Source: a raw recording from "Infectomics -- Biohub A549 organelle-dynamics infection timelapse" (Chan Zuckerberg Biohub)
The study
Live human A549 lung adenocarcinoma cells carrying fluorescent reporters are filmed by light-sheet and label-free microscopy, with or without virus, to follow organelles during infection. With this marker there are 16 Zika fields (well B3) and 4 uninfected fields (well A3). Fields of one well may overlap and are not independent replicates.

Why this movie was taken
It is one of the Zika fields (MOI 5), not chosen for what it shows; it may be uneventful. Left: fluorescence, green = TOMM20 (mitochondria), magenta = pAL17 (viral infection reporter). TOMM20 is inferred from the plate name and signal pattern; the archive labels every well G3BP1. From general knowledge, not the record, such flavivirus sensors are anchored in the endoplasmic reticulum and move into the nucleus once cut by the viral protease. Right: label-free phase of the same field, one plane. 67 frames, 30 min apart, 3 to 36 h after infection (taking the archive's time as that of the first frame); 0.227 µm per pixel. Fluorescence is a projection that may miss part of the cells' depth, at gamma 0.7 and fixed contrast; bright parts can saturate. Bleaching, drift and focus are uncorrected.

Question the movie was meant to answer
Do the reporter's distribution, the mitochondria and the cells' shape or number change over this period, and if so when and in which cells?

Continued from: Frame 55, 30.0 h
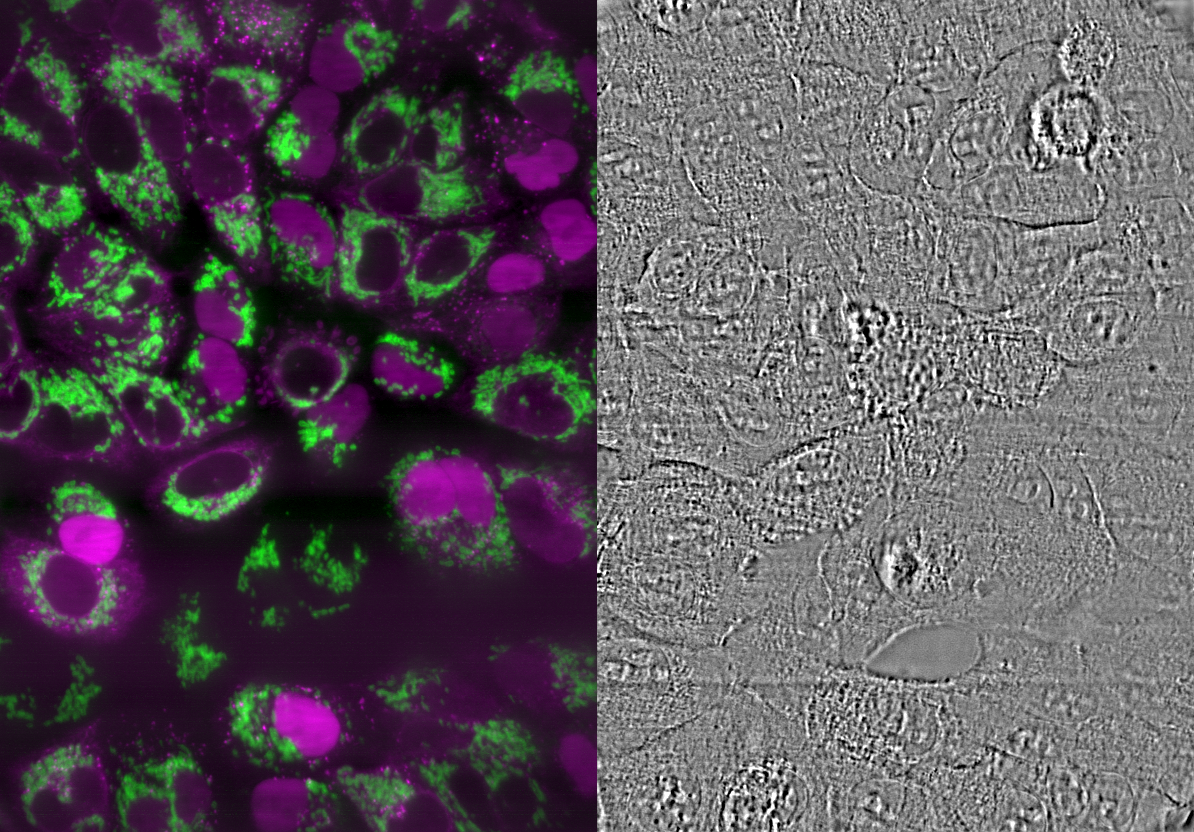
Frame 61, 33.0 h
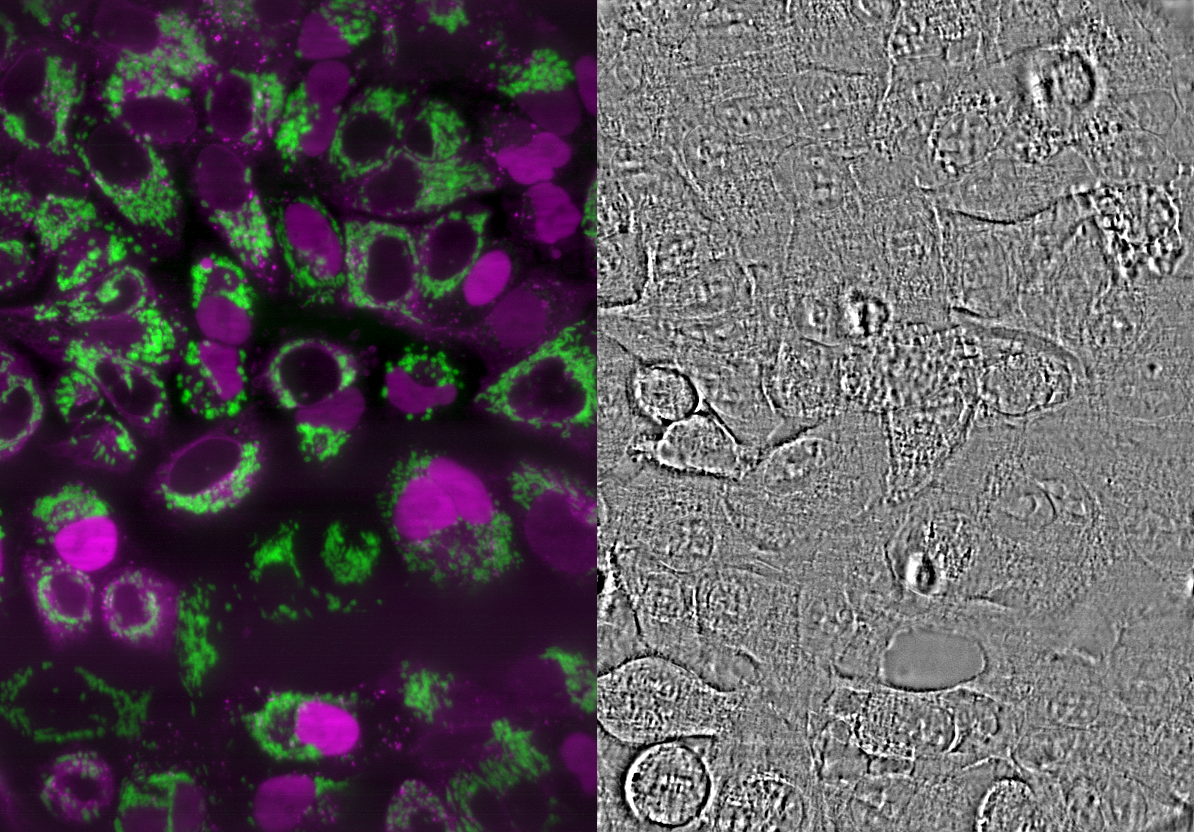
Cells whose nuclei exclude pAL17 start a new round of division, while a cell with a filled nucleus abruptly turns unhealthy. At lower left, the cell touching the brightest nucleus retracts by 31.0 h as pAL17 strands enter its nuclear area, probably as its envelope and ER reorganise. It is round at 31.5 h and has split by 32.0 h. Its daughters regather mitochondria around nuclei that again exclude pAL17, so nuclear re-formation alone does not fill nuclei here. A left-edge cell rounds by 32.0 h and becomes two bodies by 33.0 h. Another, near the lower left corner, is still round, with a probable metaphase plate.

In the right-hand column, the second filled cell is flat until 32.5 h, then shows coarse, high-contrast blebs and an uneven nucleus at 33.0 h. This suggests apoptosis, possibly virus-linked, but cells with dark nuclei have also blebbed, and it could recover.

The blebbing cell beside the smaller gap loses most blebs and its TOMM20 ring thickens, again suggesting reversible stress. No dark nucleus clearly fills.

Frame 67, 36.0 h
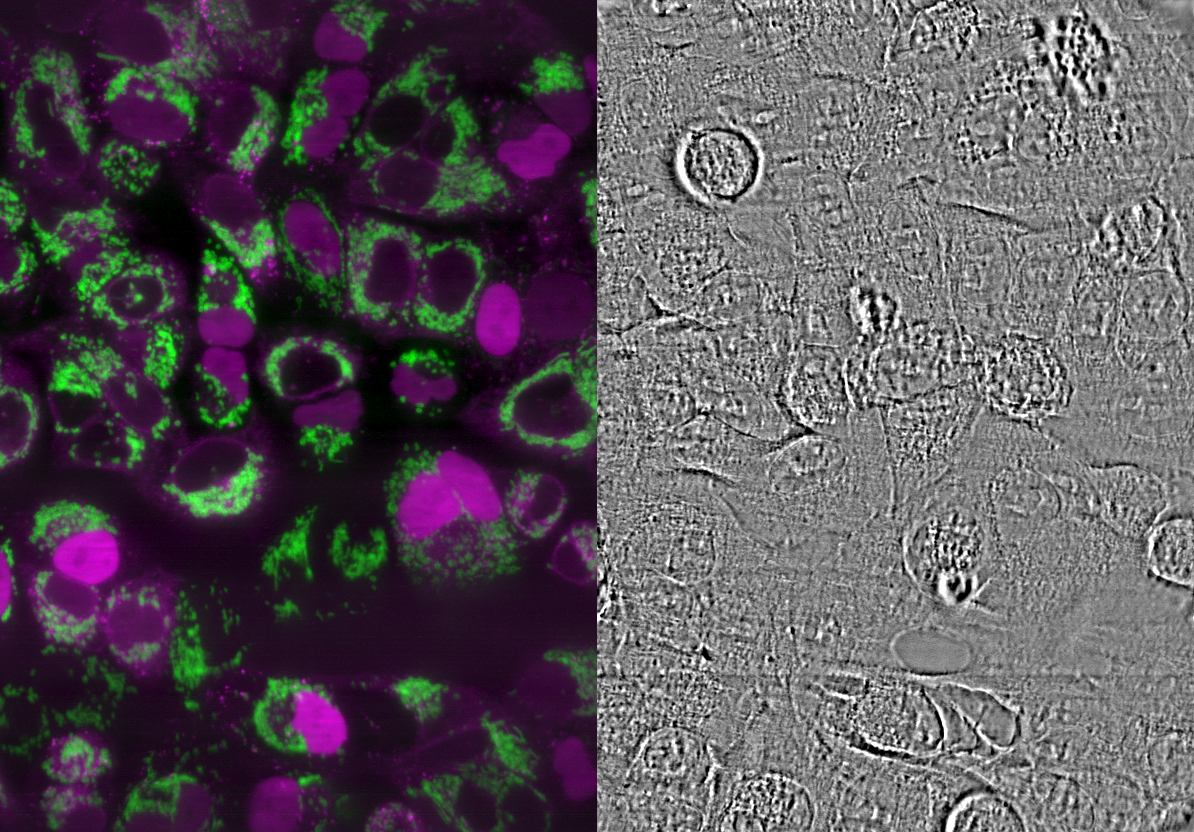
Cells whose nuclei exclude pAL17 keep dividing to the end, while the blebbing filled cell in the right-hand column probably dies. Its nucleus is shrunken and broken up at 33.5 h and has lost its pAL17 by 34.0 h, leaving a rough mass in phase, which fits a leaky nucleus and membrane after apoptosis. The filled cell right of the smaller gap, with beaded mitochondria and a kidney-shaped nucleus, also turns compact and rough by 36.0 h.

A large cell at the right edge without a filled nucleus rounds by 35.0 h, blebs at 35.5 h and is two daughters by 36.0 h. The lower-left rounded cells split around 34.5 h and flatten, and an upper-left cell has been round since 35.0 h, its mitochondria in short pieces, probably in mitosis. Beside it another nucleus, dark at 33 h, fills modestly by 36.0 h, so cleavage still reaches new cells.

The long-rounded upper-right cell breaks into coarse blebs at 35.5 h, so it probably dies too.

Overall, nuclear pAL17 rose in the first cells at about 14–16 h and spread cell by cell to about fifteen by 30–36 h; death and mitochondrial fragmentation were not confined to them. No comparable filling appears in uninfected cells, so infection-dependent cleavage is very likely, though no viral marker confirms it.

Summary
These A549 cells keep growing as a sheet in the presence of Zika virus while pAL17 moves into the nucleus of one cell after another. If pAL17 is an ER-anchored sensor, viral protease releases it for nuclear import. At 3 h, nuclei are dark or hazy, as in uninfected cells, and TOMM20 marks mostly tubular mitochondria. Cells spread, migrate and divide from the start, with a mitotic wave around 15–17.5 h; mitochondria break into short pieces as cells round, then regather in the daughters. The first nuclei pass their cytoplasm at about 14–16 h, and distinctly filled ones number about eight at 24 h, thirteen at 27 h and about fifteen at 30–36 h, while touching neighbours can remain dark. Cells with dark nuclei keep dividing to the end as the gaps shrink. Deaths are scattered: one daughter fragments by 9.5 h, a cell that failed cytokinesis at 13–14 h blebs from about 25.5 h, and two more, one with a filled nucleus, probably die between 33 and 36 h. Blebbing was sometimes reversible.

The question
The movie answers it largely for the reporter. Nuclear pAL17 rises and mostly stays: first at 14–16 h in the elongated cell below the large gap, a cell above the smaller gap and one at the right, strongly by 19 h in the upper cell of the reporter-rich pair, then down the right-hand column at about 15, 20, 22 and 26.5 h. Two uninfected fields show no such filling up to 36 h, and another field of the infected well shows it too, so infection-dependent cleavage is very likely; no viral marker confirms it. Mitochondria beaded in some filled cells by 27 h, but also shortened in dark-nucleus cells by 30 h, and some filled cells kept networks. Some filled nuclei became kidney-shaped or lobed; other shape changes were not confined to filled cells. Divisions probably outnumber deaths, though cells were not counted.

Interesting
1. Cells in contact, even sisters, respond at different times. In the reporter-rich pair one nucleus is among the brightest while the other stays dark and that cell divides around 32 h; two TOMM20-poor cells at the right, probably sisters, fill about five hours apart. Viral entry, replication or antiviral response may differ. The contrast is clear, its cause unknown; staining for NS3 or viral RNA after filming would test it.

2. The completed divisions followed after about 20 h were in cells without filled nuclei. One cell whose nucleus had begun to fill at about 15 h still divided at 17 h and its daughters filled further, so early cleavage does not block mitosis. Later infection may stall the cycle, or sampling may mislead. Confidence is low; tracking every lineage with a cell-cycle reporter, in Zika and uninfected fields, would tell.

3. Some filled nuclei curve around a rounded pocket with few mitochondria and diffuse pAL17. In A549 cells Zika replication vesicles cluster on one side of the nucleus (PMC13288479), so the pocket may be such a site. Lobed nuclei also occur uninfected, so this is a guess; staining for double-stranded RNA would test it.

4. One reporter-poor cell pinched at 13.0 h, merged by 14.0 h, stayed spherical and died about 12 h later, whereas its neighbour divided normally. Cytokinesis very probably failed; nothing shows that virus caused it. Chromatin and tubulin markers, and counts in uninfected fields, would help.

